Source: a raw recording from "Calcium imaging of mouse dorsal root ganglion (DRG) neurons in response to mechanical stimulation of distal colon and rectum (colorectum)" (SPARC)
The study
The authors remove the colorectum with its nerves and T12 to S1 ganglia still attached, keep them in warm Krebs solution, and image whole ganglia while stimulating the gut mechanically (distension, mucosal shear) and chemically, to characterize colorectal afferents and locate them among the ganglia.

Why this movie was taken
It is one of many such recordings. It shows the L5 ganglion of a male mouse, 23.8 weeks, saline group. VGLUT2 sensory neurons express GCaMP6f (brighter when calcium rises); widefield. The stimulus, read from the file name, is probably graded distension (15 to 60 mmHg); onset times are not recorded. Top panel: fluorescence as deposited, reduced in size. Bottom panel: same field, aligned, each spot's rise over its baseline relative to its surroundings (black none, white 4%), lightly smoothed; it hides field-wide changes, and movement, focus shifts or debris can light it up. Rings or crescents there are probably dust. 175 frames, one in 12 of 2100, over about 35 s (timing taken from this mouse's other recordings), so brief events can be missed. Scale not recorded. Only a small share of a ganglion's neurons serve the colon.

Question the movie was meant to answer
Do any neurons in this ganglion change their calcium signal during the recording, and if so where and when?

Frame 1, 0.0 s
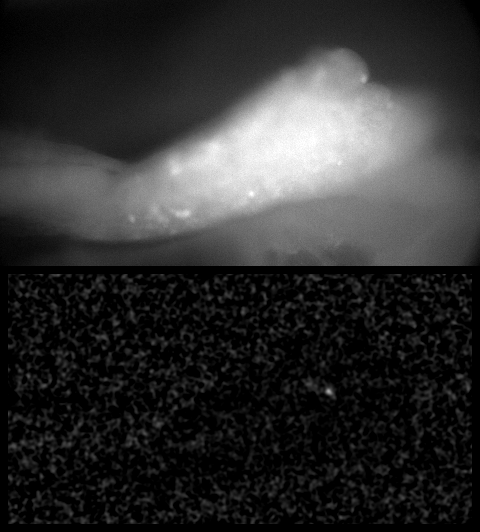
This L5 dorsal root ganglion houses the cell bodies of sensory neurons, each sending one axon branch to peripheral tissue and another to the spinal cord. In colorectal afferents, stretching the gut wall opens mechanically gated channels in the endings. The resulting spikes travel up the nerve and can invade the soma, where voltage-gated channels admit calcium and GCaMP6f brightens. Probable graded distension should separate low-threshold afferents from those needing noxious pressure. In other mouse work, colorectal somata concentrate in thoracolumbar and lumbosacral ganglia, with few in L5, so sparse responses or none would be expected here.

Most of the ganglion is at rest. The swollen, cell-rich body glows strongly because many VGLUT2 neurons overlap in widefield, while the paler nerve or root leaving its narrow end carries mainly axons. A few somata or small clusters stand out, especially near that end, but none rises clearly above its own baseline, so their brightness more likely reflects high expression, resting calcium or autofluorescence than firing.

The exception is one compact spot within the wider half, already elevated, with a fainter patch beside it. It is probably a neuron with raised calcium, perhaps spontaneously active or recovering from an earlier discharge; one frame cannot exclude movement or link it to distension.

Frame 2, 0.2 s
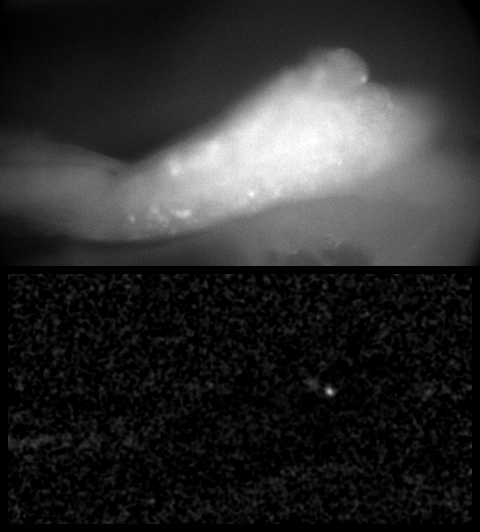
The same compact spot in the wider half of the ganglion is still elevated, and looks slightly stronger and sharper than 0.2 s ago. Its persistence makes random camera noise unlikely and fits a single soma holding raised calcium. Known GCaMP6f signals in cell bodies outlast the spikes that cause them, typically by a good fraction of a second or more, so this neuron could be firing now or still clearing calcium from spikes before the recording began. The apparent gain is too small, across two frames, to call a new discharge. The fainter patch beside it also persists, perhaps a weaker or deeper neighbour or scattered light from the same cell.

No other neuron has joined it. The faint haze along the nerve at the narrow end barely exceeds the flicker, lacks a cell-like outline and is equally strong in both frames while the tissue stays still. That points to uneven light over the nerve rather than axonal calcium or movement. Nothing yet ties the active spot to distension.

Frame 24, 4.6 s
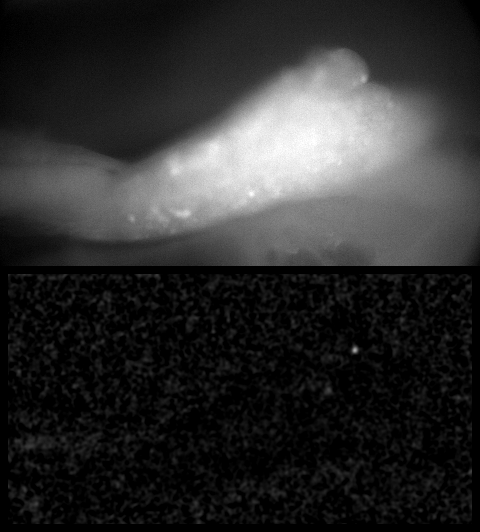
A second neuron discharges while the first recovers. At the base of the rounded lobe at the wide end, a compact spot absent at 1.0 s appears faintly by 1.4 to 1.6 s, reaches the top of the scale from 2.0 to 3.6 s, then fades but is still visible at 4.6 s. A rise within about a second and a slower fall fit spikes opening voltage-gated calcium channels, followed by pumping and buffering. In a closely related preparation, the signal of a single spike in these somata is usually over within 1 to 2 s (PMC6513768), so this longer event suggests a short train. Movement at the lobe's edge is unlikely, since the tissue holds still and no streak or crescent accompanies it.

The original spot holds for about a second, then fades over more than three seconds to about a third of its starting strength. That is slower than clearance after one spike, so this neuron was probably still firing, at a falling rate. Its neighbouring patch holds through 4.0 s and is down by half at 4.6 s; this different time course weakens my suggestion of scattered light and favours a separate, perhaps deeper, cell.

These staggered signals suggest individual firing rather than a shared volley, but cannot establish or exclude a response to distension.

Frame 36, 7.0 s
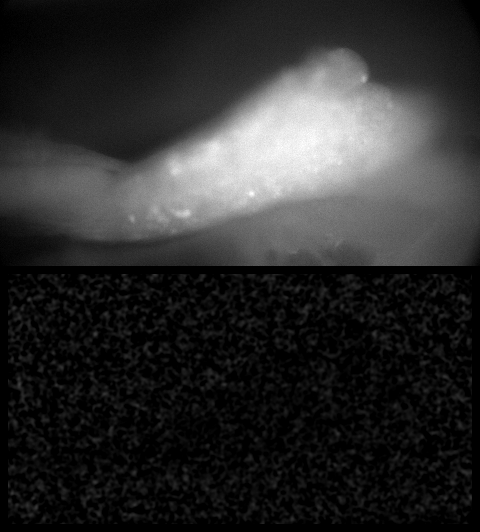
The neuron at the base of the lobe finishes clearing its calcium, and the ganglion returns to rest. Its spot pauses in its fall between 5.0 and 5.6 s, perhaps with one or two late spikes, is a trace by 6.0 s and does not return. This tail of a few seconds fits calcium extrusion and uptake into stores, plus slower GCaMP6f unbinding.

A small rise appears beside the originally active neuron from 5.4 to 6.2 s. Its centre lies about half a soma width toward the ganglion's lower border, and its outline is broader, so it is more likely an adjoining, deeper cell firing one or a few spikes than the first neuron again. The first neuron itself is close to baseline.

The nerve's haze persists to 6.6 s and vanishes by 7.0 s, when the whole field, empty bath included, dims within about 0.2 s, by about 2% over the ganglion and 5% over the nerve. The tissue does not shift, so this is a change in light on the preparation, not axonal calcium or a pull. In other recordings of this ganglion the same dimming lasts about 22 s with shear and comes in four blocks of 4 to 5 s with distension, so it probably accompanies the stimulus. If so, all firing up to now preceded the first pressure step.

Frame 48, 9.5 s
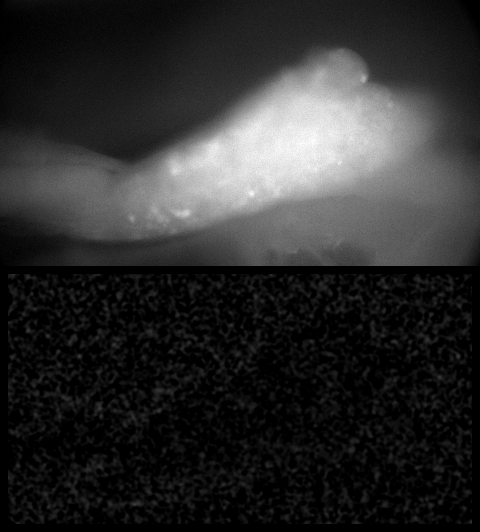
The ganglion stays quiet: from 7.0 to 9.5 s no neuron shows a calcium rise that stands clear of the flicker. A faint brightening in the wider half at 7.4 s is gone by 7.8 s, too weak and brief to count as a discharge. The neuron at the base of the lobe has not fired detectably again, which supports a single short train followed by full calcium clearance rather than continuing discharge. The bright somata near the narrow end keep steady fluorescence, as expected if high expression, resting calcium or autofluorescence sets their brightness.

The field stays in its dimmer state throughout. If that marks the first and lowest pressure step, the silence means that no neuron visible at this focus answers it in its first 2.5 s. This would suit L5, where the few colorectal afferents found in a similar preparation all needed high pressure (PMC6513768). The same study saw single spikes as rises usually above 3%, so frequent firing in a shallow soma should show here, although overlapping tissue could still hide spikes in deep ones.

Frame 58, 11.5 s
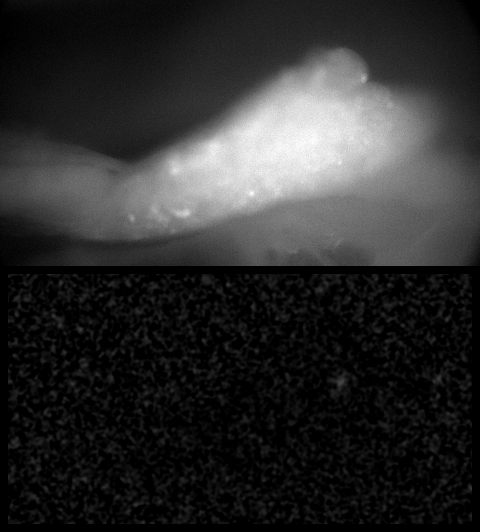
Weak calcium rises break the silence in two adjoining spots deep in the wider half of the ganglion, inward from the rounded lobe. Both are absent at 10.1 s, faint at 10.5 s and clear at 10.9 s. The one nearer the lobe strengthens to about 11.3 s and holds at 11.5 s, while its partner, toward the lower border, has already faded by 11.3 s. Different time courses at two fixed places fit two neurons, each firing a few spikes, better than one cell or tissue movement. Each rise reaches only about a quarter of the 4% scale, far below the lobe-base neuron's; fewer spikes, or deeper somata diluted by overlying fluorescence, could explain this.

The lower spot matches the one that brightened at 5.8 s, so that neuron has probably fired again. The upper one lies away from the first active neuron and is a new cell.

Both start more than three seconds into the field's dim period and near its end, which comes at about 11.5 s. If that period is the first pressure step, this delay argues against a response to its onset, though a late, sparse response cannot be excluded.

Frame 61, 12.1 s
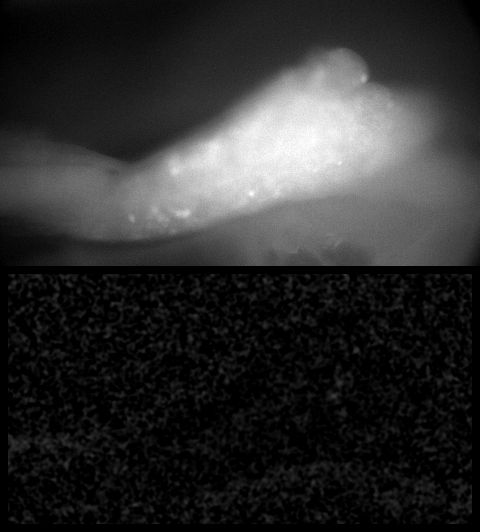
The two weak neurons deep in the wider half end their calcium signals at different times. As the upper one fades, its lower neighbour brightens again at 11.7 and 11.9 s, then both weaken by 12.1 s. The tissue stays still meanwhile, so this is not one signal sliding between cells but a second small rise in the lower neuron, probably a few more spikes about a second after its first.

The haze returns along the nerve and beneath the ganglion from 11.7 s, as the whole field, empty bath included, steps back to its brighter level. This sudden change in light, without a shift, is not axonal firing, and it cannot explain rises that began at 10.5 s. If the dim period marked a pressure step, the gut has just been released.

At the same time the lobe-base neuron begins to rise again, from a hint at 11.7 s to a faint spot at 12.1 s. A response to release is possible, but the same cell fired earlier with no such change in the field.

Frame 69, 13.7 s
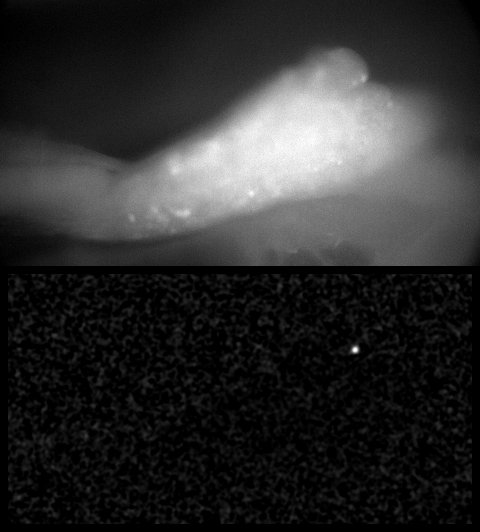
The neuron at the base of the rounded lobe fires again, about 10.5 s after its first discharge began. Its calcium signal is a faint spot at 12.1 s, clear by 12.5 s, nears the top of the scale by 13.1 s and is still climbing slowly at 13.7 s. The soma is now also visible in the raw fluorescence. The climb takes about two seconds, against less than one for the first event, which fits a train that builds up or fires more slowly at first; slow GCaMP6f unbinding would also round the rise.

The field brightened just before this rise began and dims again at 13.7 s, taking the nerve's haze with it, while this compact spot keeps growing, so neither light nor movement explains it. No other soma brightens with it. The deep pair, meanwhile, has gone by 12.7 s.

If the dim periods are pressure steps, this discharge belongs to the gap after the first one. An off-response to release would fit, but the same neuron also fired near the recording's start, before any such step, so spontaneous bursting is at least as likely.

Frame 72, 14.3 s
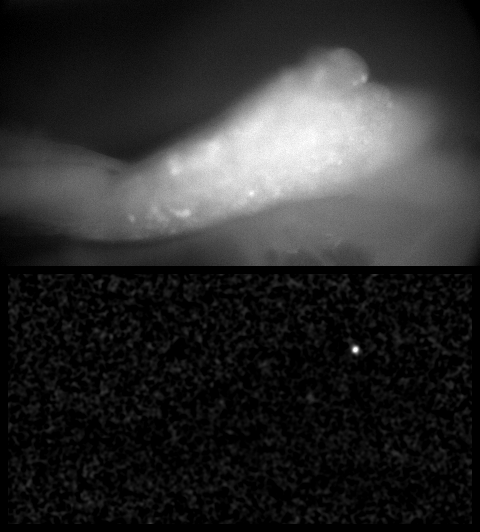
The neuron at the base of the rounded lobe keeps its calcium high, probably because it is still firing. Its soma has stayed near the top of the scale since 13.1 s and still edges upward through 14.3 s. After a single brief burst, extrusion and uptake into stores should already be lowering the signal, so continued calcium entry is the simpler reading. The 4% ceiling may hide small rises or falls, so a flat peak does not prove a steady firing rate.

In the middle of the wider half, a small spot appears at 13.9 s, persists in place at 14.1 s and weakens by 14.3 s. It is soma-sized and stands clear of the flicker, and it lies well away from both the first active neuron and the deep pair, so it is probably a further cell firing one or a few spikes. Its rise comes within about 0.4 s of the field's dimming at 13.7 s. That would suit a response to a second pressure step, but one weak event cannot separate this from coincidence. One strongly active cell still does not indicate a ganglion-wide response to distension.

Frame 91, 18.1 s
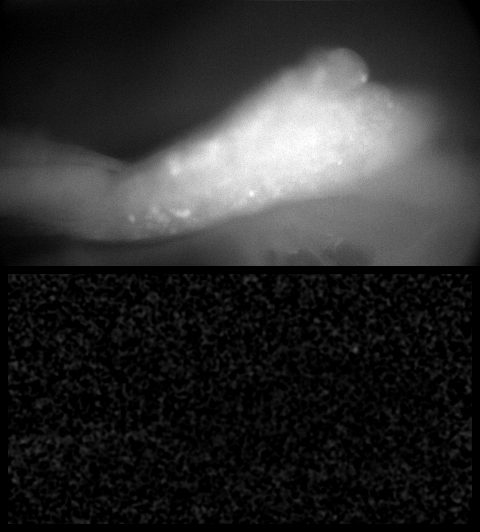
The neuron at the base of the rounded lobe stops its main discharge and clears its calcium. Its soma stays near the top of the scale through about 15.1 s, dims from 15.5 s and is faint by 18.1 s, when it has also faded from the raw fluorescence. The fall over about three seconds resembles the first event, as expected if the same pumps, stores and GCaMP6f unbinding set the pace. The peak lasts a little longer this time, roughly two seconds, suggesting a longer spike train. The soma brightens again for about a second from 17.3 s, probably with one or a few late spikes.

The middle neuron of the wider half, active at 14.1 s, rises again in the same place, peaking at 15.3 s and once more at 16.5 s before fading by about 17.1 s. Its small, compact, separate rises, roughly 1.2 s apart, fit single spikes or pairs that each clear before the next. They all fall within the field's second dim period, which ends at 18.1 s. That is where a response to a second pressure step would fall, but the lobe-base neuron was declining over the same seconds, so the two share no common drive that shows here.

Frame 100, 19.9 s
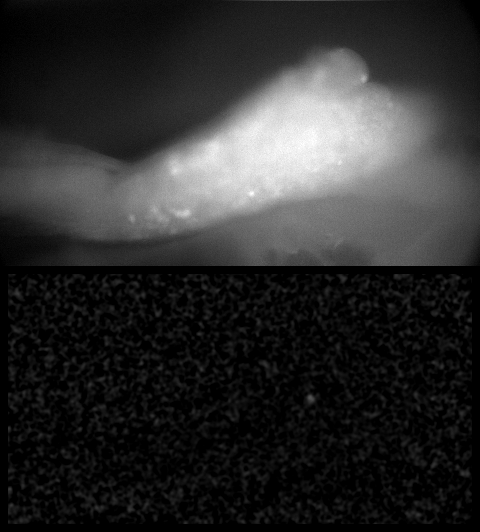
The middle neuron of the wider half fires briefly again, with a calcium signal barely hinted at by 18.9 s, clear and compact at 19.3 s, holding at 19.7 s and dimming by 19.9 s. The quick rise and early decline fit a few spikes followed by buffering and extrusion. It occupies the same spot as the small rises between 13.9 and 17 s and is larger, so this is one neuron firing repeatedly; it lies several soma widths from the neuron active at the start, which must be another cell. The lobe-base neuron, meanwhile, finishes clearing its calcium.

The haze along the nerve is present from 18.1 to 19.7 s, exactly while the whole field, empty bath included, is brighter, so it reports the light level rather than tissue being pulled. The middle neuron rises and peaks within that bright interval. If dim periods are pressure steps, this event falls in the pause between the second and third and began about 0.8 s after the apparent release. It therefore does not fit firing held up by gut stretch, though a release response remains possible.

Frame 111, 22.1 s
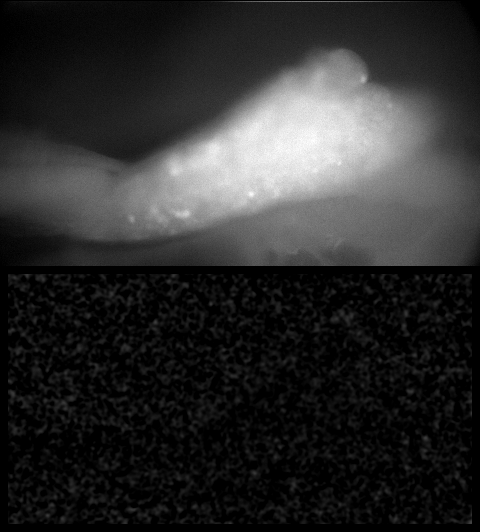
The ganglion returns close to rest as the middle neuron of the wider half finishes its brief calcium signal. Its spot is still compact at 19.9 s and only a trace by 20.5 s. Lasting under two seconds in all, the signal fits one or a few spikes whose small calcium load was quickly buffered and pumped out, in contrast to the roughly three-second decay after the lobe-base neuron's second discharge.

From 20.7 to 22.1 s no neuron shows a rise that stands well clear of the flicker. The patch that neighboured the first active neuron may be very faintly raised from 20.3 s, at about a tenth of the scale, too weak to count as firing. The lobe-base neuron stays silent, about seven seconds after its second peak.

The field has been in its dimmer state again since 19.7 s. If this is the third pressure step, more than two seconds of it have passed without a clear discharge in any neuron visible at this focus, which argues against a brisk response to its onset.

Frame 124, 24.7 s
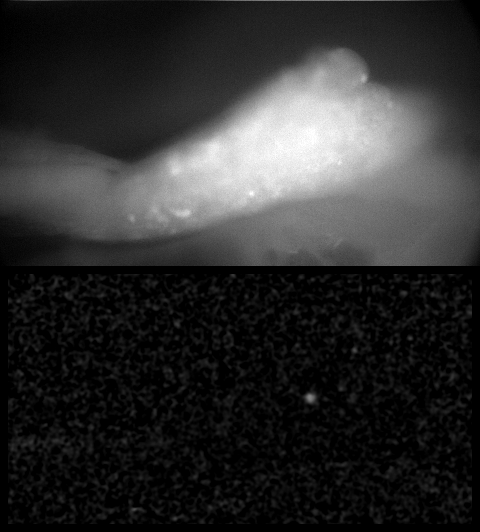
The middle neuron of the wider half builds up calcium and holds it, probably by firing a sustained train. Its compact spot is only a hint at 22.4 s, faint at 22.8 s, clear at 23.2 s and brighter by 23.8 s, then stays similar through 24.7 s. This climb over more than a second fits repeated spikes whose calcium entry outpaces clearance, then roughly balances it; slow GCaMP6f unbinding could also prolong the plateau. It is the same soma that fired briefly between 13.9 and 17 s and near 19.3 s, now more strongly; it is not the cell active at the start.

The rise begins about 2.5 s into the field's dim period. If that is the third pressure step, a delayed, slowly building response to stretch is possible, but spontaneous firing would look the same.

The lobe-base neuron is nearly silent. A faint spot at its soma around 24.6 s could be a spike or two, but small tissue shifts occur in these seconds and it is too weak to count. The nerve's haze begins to return at 24.7 s with a step in field brightness and has no bearing on the middle neuron's steady rise.

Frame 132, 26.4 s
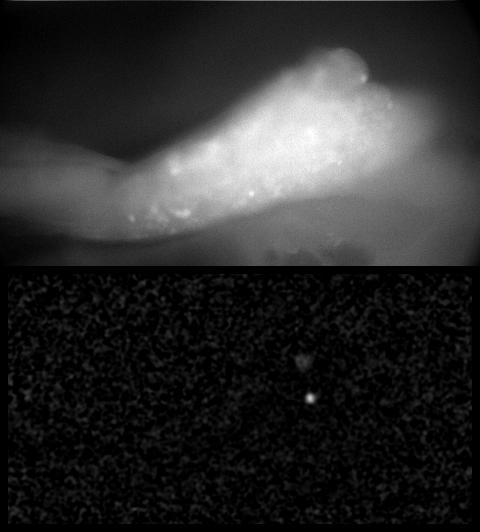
The neuron in the middle of the wider half is still firing or being reloaded with calcium, and a second neuron has joined it. The first cell's compact spot holds from 24.7 s and is brighter by 26.4 s, its highest level so far, about 3.5 s after it became clear. Slow GCaMP6f unbinding alone cannot explain that late gain, so continued spiking is the simplest reading.

The second signal, between that cell and the ganglion's upper border, appears at 25.7 s and holds through 26.4 s. Its broad, soft outline and low amplitude suggest a deeper soma firing a few spikes. The overlap could reflect shared gut input, but onsets nearly three seconds apart argue against one synchronous volley.

The nerve's haze lasts from 24.8 to about 26.2 s, again only while the whole field is brighter, and both signals outlast it. If bright intervals are the pauses between pressure steps, the middle neuron goes on gaining calcium after the gut is released and the deeper one starts about a second into the pause. Neither behaviour fits firing driven simply by the stretch. The lobe-base neuron stays near silent.

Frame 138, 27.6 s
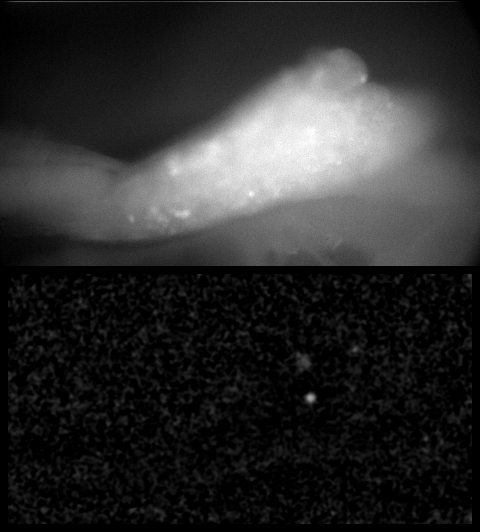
Two neurons in the wider half keep their calcium raised together, and the neuron at the base of the rounded lobe may be starting a third discharge. The middle neuron's compact spot persists through 27.6 s, slightly dimmer than at 26.4 s, more than four seconds after it became clear. That fits continued spiking, perhaps at a falling rate, with extrusion beginning to overtake entry. The softer, probably deeper neuron toward the upper border has now held its weak signal for about two seconds and is slightly stronger, longer than a few spikes at onset would readily explain, so it is probably still firing sparsely.

A trace at the lobe base at 27.4 s becomes a faint spot at 27.6 s, about 15 s after that neuron's second discharge began. This is too little to confirm firing, and the longer gap would argue against a fixed rhythm.

The field has been dim, and the nerve free of haze, since 26.4 s. If this is the fourth and highest pressure step, the lobe-base rise starts about a second into it, while the two established signals began before it and simply continue. None of the three shows a clear jump at its onset.

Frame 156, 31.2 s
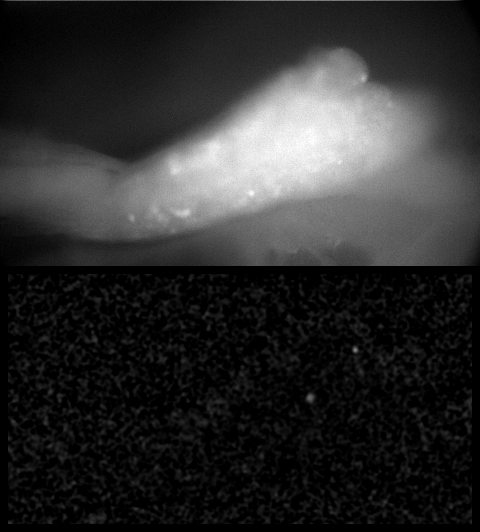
The neuron at the base of the rounded lobe does discharge a third time, confirming the faint start at 27.6 s. Its calcium signal is clear by 28.0 s, dips slightly near 29.2 s, rises to a second, higher peak near 30.2 s, then dims by 31.2 s without disappearing. Two peaks suggest two bouts of spikes within about three seconds. Small tissue shifts, with faint crescents on the lobe, occur between 28.8 and 30.4 s and may deepen the dip, but the compact spot precedes and outlasts them. The roughly 15 s gap, after one of about 10.5 s, points to irregular bursting rather than a fixed rhythm.

The middle neuron declines slowly over the same seconds yet remains raised at 31.2 s, about eight seconds after becoming clear. Its earlier brief event here cleared in under two seconds, so continued but slowing spikes are likelier than slow clearance alone. The softer, deeper neuron fades from 28 s and is gone by about 29.6 s. These different time courses argue against one shared volley.

The field's dim period ends at 31.2 s. If it was the highest pressure step, the lobe-base burst fell within it, but the same neuron's first burst preceded every such step, so a link to distension remains unproven.

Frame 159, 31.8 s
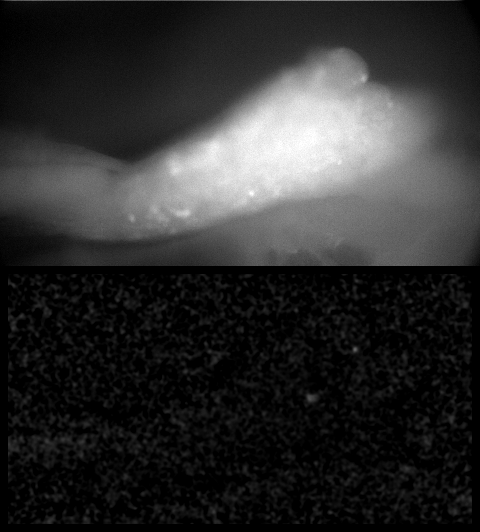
The neuron at the base of the rounded lobe keeps clearing calcium after its third discharge: its compact spot dims from 31.2 to 31.8 s but remains visible. The gradual fall fits extrusion and store uptake with few or no new spikes, as after its first two discharges.

The middle neuron also weakens, though less steadily. Its spot holds through 31.4 s, then looks broader and dimmer by 31.8 s. Slowing spikes could explain the dimming. The spread is slight and comes just after small tissue shifts, so I would not call it a neighbouring soma joining in.

The nerve's haze is back by 31.4 s because the whole field, empty bath included, stepped up in brightness at 31.2 s, as it did at 11.5, 18.1 and 24.8 s. Between these steps lie dim periods of about 4.4 to 5.1 s, four in all, matching the four 5 s pressure steps used in a closely related preparation (PMC6513768). That match makes it likely that they are the graded distension, now over. No neuron starts or stops abruptly with this last step.

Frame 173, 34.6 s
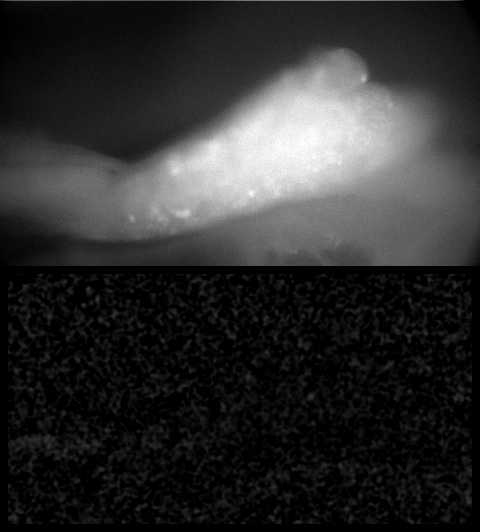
The middle neuron recovers slightly before falling nearly silent, while the neuron at the base of the rounded lobe finishes clearing its third calcium load: it is a trace at 32.2 s and gone by about 33 s. The middle soma is dim at 32.2 s, brighter and compact at 32.8 to 33.4 s, then fades to a trace by 34.6 s. The tissue is still and the light steady over these seconds, so the rebound suggests a few more spikes before firing stopped. Its calcium stayed raised for about 11 s, far longer than clearance of one burst would explain.

The field remains at its brighter level, with haze along the nerve, throughout. If the last pressure step ended at 31.2 s, the middle neuron kept firing for about two seconds after it. Persistent discharge after stretch could do this, but so could firing that never depended on the gut.

Near the recording's end, the ganglion is almost at rest. Three compact somata fired clearly (the first neuron, the lobe-base neuron and the middle one), with a few weaker, probably deeper cells. Their staggered timing shows individual activity and does not by itself identify colorectal afferents.

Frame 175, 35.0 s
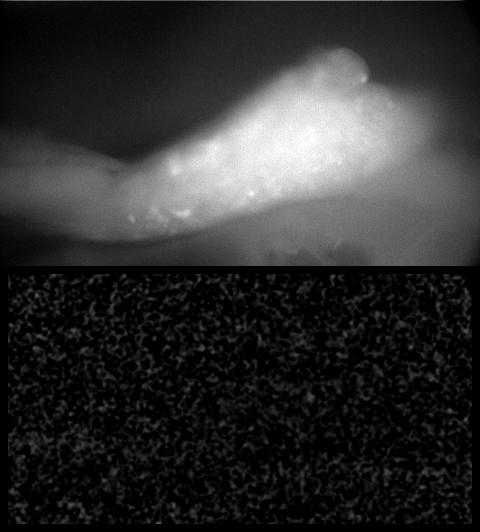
The ganglion ends the recording almost at rest, with the middle neuron clearing the last of its calcium. Its soma leaves only a trace near the flicker from 34.6 s; it looks a little stronger at 35.0 s, but the final frame is noisier everywhere, so this does not show renewed firing. The neuron at the base of the rounded lobe stays silent, and no other cell joins in. The field remains at its brighter level, with steady haze along the nerve.

Over the whole movie, the lobe-base neuron fired three clear trains, beginning near 1.4, 11.8 and 27.4 s. The middle neuron, one soma, gave small rises between 13.9 and 17 s, a brief event near 19.3 s and a long one from about 22.8 s. Set against the four dim periods that probably mark pressure steps, the lobe-base neuron started once before them all, once in a pause and once inside the last; the middle neuron's events also ignore their boundaries. Firing that mostly does not depend on distension is the simplest reading, though without recorded pressures neither cell can be excluded as a colonic afferent.

